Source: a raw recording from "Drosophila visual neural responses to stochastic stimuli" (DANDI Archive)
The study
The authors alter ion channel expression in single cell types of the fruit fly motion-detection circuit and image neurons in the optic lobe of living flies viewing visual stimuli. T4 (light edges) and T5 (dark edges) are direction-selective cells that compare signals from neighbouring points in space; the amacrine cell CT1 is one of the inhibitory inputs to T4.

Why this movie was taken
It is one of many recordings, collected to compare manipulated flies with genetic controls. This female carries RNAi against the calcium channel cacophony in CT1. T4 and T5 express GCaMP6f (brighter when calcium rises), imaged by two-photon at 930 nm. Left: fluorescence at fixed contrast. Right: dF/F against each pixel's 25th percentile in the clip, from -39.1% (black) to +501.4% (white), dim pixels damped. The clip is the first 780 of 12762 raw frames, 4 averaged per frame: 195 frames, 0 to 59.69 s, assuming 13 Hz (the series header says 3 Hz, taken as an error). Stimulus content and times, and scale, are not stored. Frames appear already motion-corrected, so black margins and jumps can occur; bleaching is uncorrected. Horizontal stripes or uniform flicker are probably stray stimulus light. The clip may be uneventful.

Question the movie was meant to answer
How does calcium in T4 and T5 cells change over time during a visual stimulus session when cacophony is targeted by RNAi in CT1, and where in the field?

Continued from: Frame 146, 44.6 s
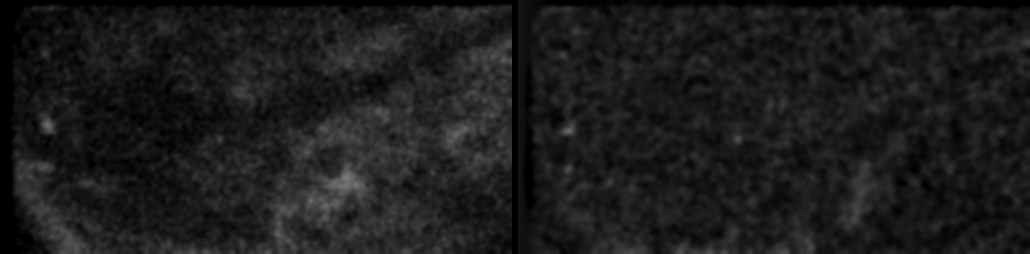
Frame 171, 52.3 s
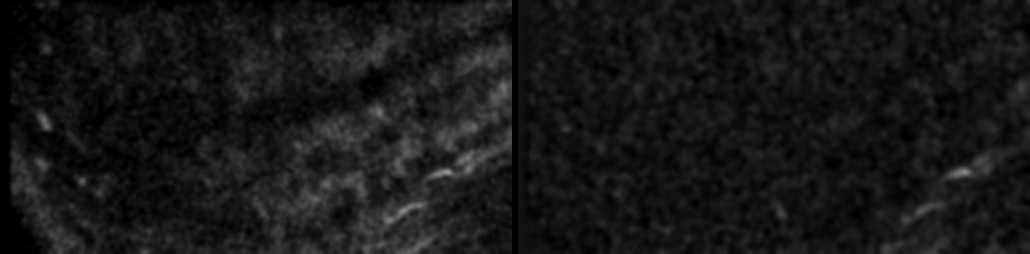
A fourth T4/T5 wave crosses the neuropil toward the tissue edge, and two thin processes then stay active. At 46.2 s patches on both sides of the dark lane brighten. The active zone then shifts toward the edge, to a cluster at 46.8 s and a compact oval group of terminals at 47.1 s, at about 200% dF/F, and most of it has faded by 47.4 s. The path nearly repeats that of the third wave, on the lane side, but dF/F is weaker. Other flies, controls included, show a sweep at this time.

The tissue-edge strip stays quiet, as in the second wave, and stray light falls from about 44 to 50 s. Both fit a dark edge driving T5 rather than T4, though this is inferred.

At 48.6 s bright streaks beside sub-baseline strips mark real displacement. A small spot bordering the lane nevertheless lasts from 47.1 to about 49.8 s.

Two curved processes deeper in the neuropil then stay bright through 52.3 s while the rest of the map is flat. Their persistence suits a local calcium rise, but changing shape leaves slow focal drift possible. CT1's role remains untested.

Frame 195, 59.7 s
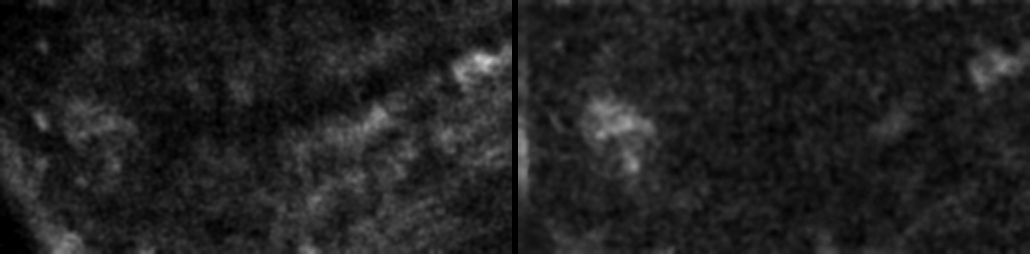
The T4/T5 arbors fall back to near-resting calcium, and then the response seen at 8 to 11 s begins again. Of the two curved processes, one is gone by 53.5 s and the other by 54.8 s, and the map reaches its lowest activity near 56 s. Clearance could explain this, though softer striations also suit some focal drift.

From about 56.3 s a spot in the striated band brightens, becoming paired lobes that peak at 57.8 s. Two stretches bordering the lane then rise, and by 59.7 s the lobes have gone while a diffuse, lobed patch lights up in the sparsely labelled tissue near the edge. Sites and order match the cluster, stretches and patches of 8.3 to 11.1 s, about 49 s earlier, and stray light is rising as it was then. The stimulus cycle has probably restarted, with a new sweep just beginning as the clip ends.

Edge spots nearly keep their places, although the frame margin shifts at 57.2 s. The clip thus shows four ordered waves, two in each direction, and the start of a repeat. Control flies also show them, so CT1's contribution remains untested.

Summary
T4 and T5 cells combine excitation and inhibition from neighbouring points in space, so motion in a preferred direction depolarizes them and raises calcium, which GCaMP6f reports. CT1 supplies some of that inhibition, and losing cacophony should weaken its transmitter release. In this movie four ordered waves of activity crossed the T4/T5 arbors. The first (11.1–13.2 s) and second (23.4–25.2 s) travelled from near the tissue edge into the striated band. The third (33.8–35.7 s) and fourth (46.2–47.4 s) travelled the opposite way, along a path nearer the dark lane. Each site rose within about 0.3 s and fell within about a second as the next one lit up. After the first two waves some terminals in the striated band stayed active for seconds (12.9–20 s, 25–28 s), and after the third a group bordering the lane did so (37–39 s). The map was nearly flat near 6, 30.5–32.3 and 56 s. From about 57 s the sequence of 8–11 s repeated, roughly 49 s later. The brain did move briefly, for example at 19.7, 28.9, 32.9, 36.0, 39.4 and 48.6 s, but the waves are not explained by it: landmarks stayed recognizable while they passed, and other flies, controls included, show sweeps at similar times.

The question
In this CT1-knockdown fly, T4/T5 calcium rose in stimulus-timed waves across the neuropil, above about 450% dF/F in the first and third and weaker in the fourth, with longer local rises where waves ended. Sites on the two paths preferred one direction of travel. One on the first path exceeded 450% in the first wave and reached about 160% in the third; one on the lane side reached about 480% in the third and about 40% in the first. Some direction preference therefore survives the intended knockdown. The stimulus is not stored, so the direction of visual motion is unknown. A control fly shows the same four sweeps, but single flies and different fields of view cannot show whether their size or selectivity is altered by losing cacophony in CT1.

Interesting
1. Opposite waves used separate bands on either side of a dark gap. They may be lobula plate layers with opposite preferred directions, as known from other work (PMC5582866). I am fairly sure of the separate paths and moderately sure of the layers. Logged stimulus directions and a layer marker would test it.

2. The tissue-edge strip flared in the first and third waves, while stray light rose, and stayed almost quiet in the second and fourth, while it fell. The strip may hold T4 dendrites, with light edges driving T4 in waves one and three and dark edges driving T5 in waves two and four. Confidence is moderate. Labelling T4 or T5 alone, with known edge polarity, would settle it.

3. Some terminals stayed active for seconds after a wave had passed, in the striated band and beside the lane. They may be receiving lasting drive from a brighter or stationary pattern, or be less well inhibited when CT1 is weakened. I am sure of the persistence and unsure of the cause. Comparing its duration in matched controls over many stimulus cycles, with a calcium-insensitive red marker to exclude movement, would test it.

